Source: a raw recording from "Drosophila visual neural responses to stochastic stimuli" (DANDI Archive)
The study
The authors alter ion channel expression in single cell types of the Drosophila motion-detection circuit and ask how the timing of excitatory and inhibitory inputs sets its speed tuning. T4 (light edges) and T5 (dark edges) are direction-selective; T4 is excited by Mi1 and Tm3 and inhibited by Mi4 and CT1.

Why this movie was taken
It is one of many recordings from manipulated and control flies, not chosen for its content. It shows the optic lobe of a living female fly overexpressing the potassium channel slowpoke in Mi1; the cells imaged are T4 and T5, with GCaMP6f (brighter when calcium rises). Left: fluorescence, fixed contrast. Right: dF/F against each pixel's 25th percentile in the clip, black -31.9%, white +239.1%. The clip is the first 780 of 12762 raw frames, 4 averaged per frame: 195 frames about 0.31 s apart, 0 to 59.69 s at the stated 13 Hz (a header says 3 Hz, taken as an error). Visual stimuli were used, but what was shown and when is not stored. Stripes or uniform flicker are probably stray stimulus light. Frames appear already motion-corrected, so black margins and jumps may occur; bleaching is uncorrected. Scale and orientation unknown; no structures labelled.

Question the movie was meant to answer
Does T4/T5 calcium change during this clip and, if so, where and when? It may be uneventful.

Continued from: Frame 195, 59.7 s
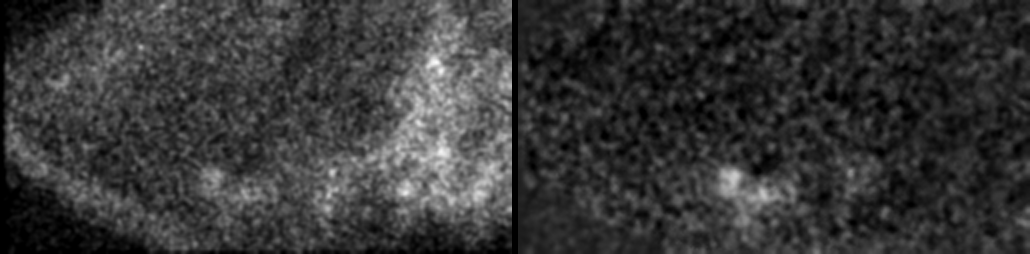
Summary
T4 and T5 report the direction of moving edges. In other work T4 answers light edges and T5 dark edges, and axons sort by preferred direction into adjacent lobula plate layers [PMC5582866]. Here Mi1, an input to T4, carries extra slowpoke, but this fly alone cannot show its effect; genetic controls show the same kind of travelling response at the same times.

After a broad, brief rise at 0.6 to 0.9 s, the population rests for most of the minute, except that sharp groups of active processes sweep across the dim neuropil at about 11.1–13.8, 23.1–25.5, 33.2–35.1 and 45.2–47.4 s, and a new sweep begins at 59.1 s. The first, second and last run away from the margin, the third and fourth toward it. Each place stays active for about 0.6 to 0.9 s, which fits calcium entry as an edge passes, then extrusion and buffering. The brain shifts by only a few pixels while activity crosses as much as two thirds of the frame height, so movement does not explain the sweeps. Background light rises around the first, third and last sweeps and falls around the second and fourth, so bright and dark edges probably alternate.

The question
Yes. T4/T5 calcium changes clearly, as travelling local transients in the dim neuropil at the times above, strongest at 12.0–12.9 and 34.5 s. Between sweeps no front is seen, whether the background is high or low, so these cells follow the moving edge and not steady light. The margin strip joins in only when light rises; a group at the outer tissue edge and one beside the bright band are strong mainly when light falls. These are probably T4 and T5 compartments respectively, but the anatomy is unlabelled. Similar timing in other flies points to a shared stimulus, although no stimulus record is stored. Whether slowpoke mattered cannot be said.

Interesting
1. Sweeps in opposite directions use adjacent lanes. At the same depth the lane for travel toward the margin lies nearer the bright band, by roughly a tenth of the field's width, for both light and dark edges; a second slowpoke fly shows a similar separation. They are probably two lobula plate layers. I am fairly sure of the separation, less of the layer names. Edges in known directions with a layer marker would test it.

2. Light polarity selects the place. The margin strip could be T4 dendrites in the medulla and the outer-edge group T5 dendrites in the lobula, with a thin process at 12.3 s as a T4 fibre. Confidence is moderate. Separate T4 and T5 driver lines and an anatomical stack would decide.

3. The dim neuropil also brightens diffusely at 20.6–21.8 s, by about a fifth, without a travelling front, a clear change in background light or a counterpart in other flies. The fly's own movement, a change of state or a slight focus change could cause it. The rise is clear; its cause is not. Walking records and a calcium-insensitive red marker would separate these.

